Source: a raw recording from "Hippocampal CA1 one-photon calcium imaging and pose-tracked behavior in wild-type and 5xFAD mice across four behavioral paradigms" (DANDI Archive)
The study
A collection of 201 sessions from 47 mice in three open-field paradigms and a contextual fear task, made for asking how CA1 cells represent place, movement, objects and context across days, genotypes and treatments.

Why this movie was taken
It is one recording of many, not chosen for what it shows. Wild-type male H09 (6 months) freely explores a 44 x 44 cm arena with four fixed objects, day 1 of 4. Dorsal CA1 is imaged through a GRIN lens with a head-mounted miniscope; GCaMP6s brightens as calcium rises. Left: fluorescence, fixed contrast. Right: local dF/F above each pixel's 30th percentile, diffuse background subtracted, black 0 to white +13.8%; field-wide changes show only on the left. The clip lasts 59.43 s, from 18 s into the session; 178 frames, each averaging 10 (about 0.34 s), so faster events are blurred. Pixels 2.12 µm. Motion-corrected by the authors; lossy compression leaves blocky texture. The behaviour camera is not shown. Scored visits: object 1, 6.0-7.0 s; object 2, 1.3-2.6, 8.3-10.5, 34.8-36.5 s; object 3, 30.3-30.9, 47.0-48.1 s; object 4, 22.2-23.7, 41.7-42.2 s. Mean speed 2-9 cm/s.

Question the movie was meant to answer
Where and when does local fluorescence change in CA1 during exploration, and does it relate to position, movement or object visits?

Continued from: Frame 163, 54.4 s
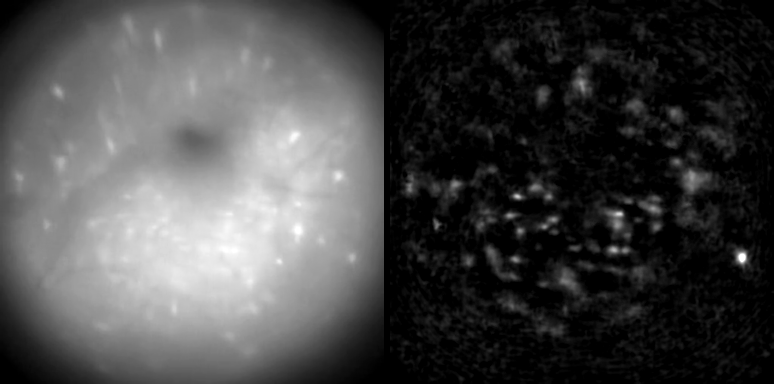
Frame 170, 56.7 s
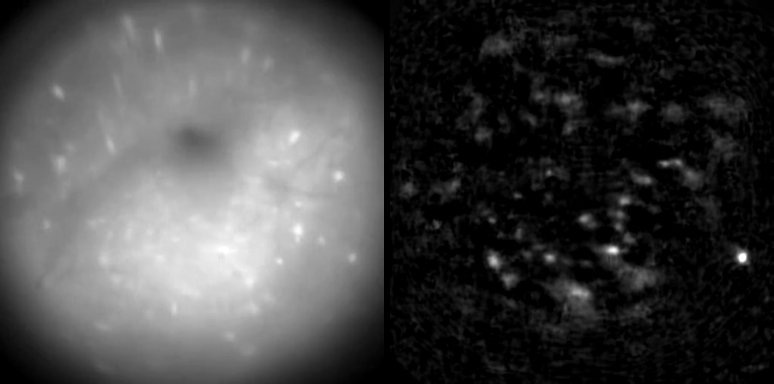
CA1 narrows its scattered activity to fewer, stronger sources, again with no object visit scored. Most of the small sources dotting the patch fade by 55.7 s as the raw texture smooths, which strengthens the suspicion that focus exaggerated the earlier spread.

Several compact sources, probably single somata, gain strength on their own schedules. Two emerge inside the patch by 55.1 s, peak around 55.7-56.1 s and dim, as expected when a burst ends, while one at the patch's edge stays bright longer. A source already active at 54.4 s, the neuron shared by the object 4 and object 3 visits, weakens, then climbs to lead the patch at 56.7 s, in the raw image too, so renewed spiking is likely. A broad glow beside it swells and wanes, probably out-of-focus cells or neuropil, and elongated sources switch on toward the flank by 56.4 s.

Different places along H09's path could order these rises. The distant soma has been bright for over 13 s at an almost flat level, while H09 kept moving at 4-9 cm/s, roughly 90 cm in all, through the centre and along the wall. Neither a single field crossing nor a long pause fits; an interneuron, a non-neuronal cell or abnormal calcium handling are possible.

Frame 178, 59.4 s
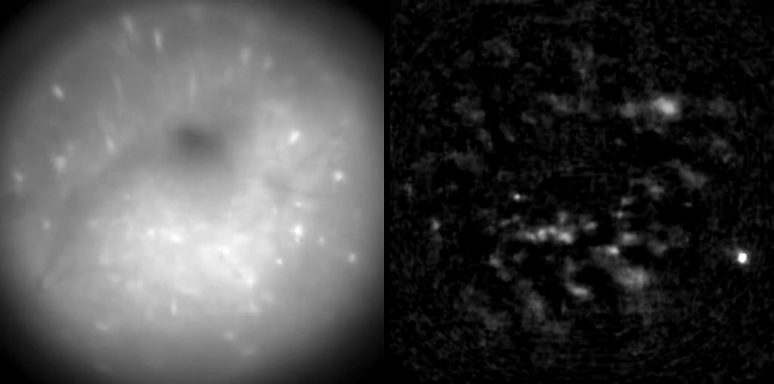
CA1 ends the clip still handing activity between cells, with no object visit scored since 48.1 s. The neuron leading the patch holds its brightness to about 57.1 s, then dims gradually, which fits waning spikes and slow GCaMP6s decay. A compact neuron toward the dark zone brightens by 57.8 s and soon fades.

Deeper in the patch, a source emerges by 57.8 s, resolves into an adjacent pair by 58.1 s, and gains neighbours until they form a row by 59.1-59.4 s, in the raw image too. These staggered onsets favour several neurons recruited in turn, although sharper raw texture means focus may exaggerate the row. A separate soma peaks around 58.4 s and then dims. Beyond the dark zone, a broad glow rises by 59.1 s, probably out-of-focus cells or neuropil.

The distant soma has stayed bright for about 16 s, so sustained firing or abnormal calcium handling remains possible. Across the clip, cells turned over with or without contact; separating place from movement needs H09's track and repeated passes.

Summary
CA1 pyramidal neurons fire in bursts set by their inputs, while inhibition keeps most cells quiet. Spikes admit calcium, which GCaMP6s reports with a slow decay; isolated events here typically halve in 2-4 s. In other work, place, speed and objects shape this firing.

Here, a small, changing subset of cells was active throughout. A neuron bordering the dark zone rose around H09's first object 2 visit, peaked afterwards (3.4-4.0 s), and fired again, slightly more strongly, at 16-17 s with no visit scored. A second dark-zone neuron, about 150 µm away, switched on at 14.4 s, peaked near 16-17 s and declined only slowly past 28.5 s. A group lit up with object 4 contact (22.2-23.7 s), then activity concentrated in an arc (28.5 s). Recruitment before object 2 (34.2 s) and object 4 (40.6 s) preceded contact. A distant soma switched on at about 43 s and was still bright at 59.4 s, while new rows and pairs formed elsewhere. Staggered onsets and unequal fading suggest separately driven neurons. The tissue stayed still to well under a cell's width; small texture changes mean focus may have exaggerated some patterns.

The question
The movie answers this partly. It shows where and when: changes are local, concentrated in the dense patch and around the dark zone, with a different active set at 0.0, 15.4, 28.5, 44.0 and 59.4 s.

Object visits: contact is a poor general explanation. Cells turned over without visits (10.5-22.2 s and after 48.1 s), many rises preceded contact, and across about 146 sources the rises in repeated visits to one object barely correlated (-0.05 to 0.14). The 22.2-23.7 s group looked visit-linked, but its strongest cells stayed quiet at the second object 4 visit, and one of its sites lit up instead at object 3 (47.5 s). Several sites returned away from any one object. Onsets were somewhat commoner during visits, but not beyond chance in so short a clip.

Movement: the total area of local activity did not follow H09's mean speed, whereas the diffuse raw glow did (rank correlation about 0.5), as it also did on H09's next day and in another mouse. That glow could be neuropil activity, blood flow or residual motion.

Position: onsets were equally common in the centre and by the wall. Place tuning of single cells cannot be tested without the full track and repeated passes.

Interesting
1. Two compact cells outlast ordinary events, which stay above half height for about 5 s. The second dark-zone neuron did so for roughly 12 s, declining steadily; the distant soma held a nearly flat level for 16 s while H09 travelled about a metre. A few such sources (at or above 12 s) also occur in the other wild-type clips examined. Sustained firing, an interneuron, a glial cell (the CAG promoter is not neuron-specific) or disturbed calcium handling could explain them. I am confident they outlast a single burst, but unsure of the cause. Speed alignment and cell-type labelling could test this.

2. Several bright raw sources outside the patch, some streak-like, keep their contrast to within about 5% through the clip. They could be cells with high resting calcium or heavy GCaMP expression, with streaks caused by processes or lens aberration. I am fairly sure they are stable. Histology and two-photon imaging could separate these.

3. The arc at 28.5 s, about 200 µm across, borders a smooth interior as diffuse glow falls. CA1 neighbours do not generally share place fields (PMC12933062), so shared tuning is a weak explanation. Tissue tilt could contribute. Slow, local calcium waves of 200-300 µm have been reported in CA1 after viral expression of calcium indicators (PMC11265795); no clear travelling front is seen here, so this is only a possibility. Its recurrence, head acceleration and a focal-plane series would help.

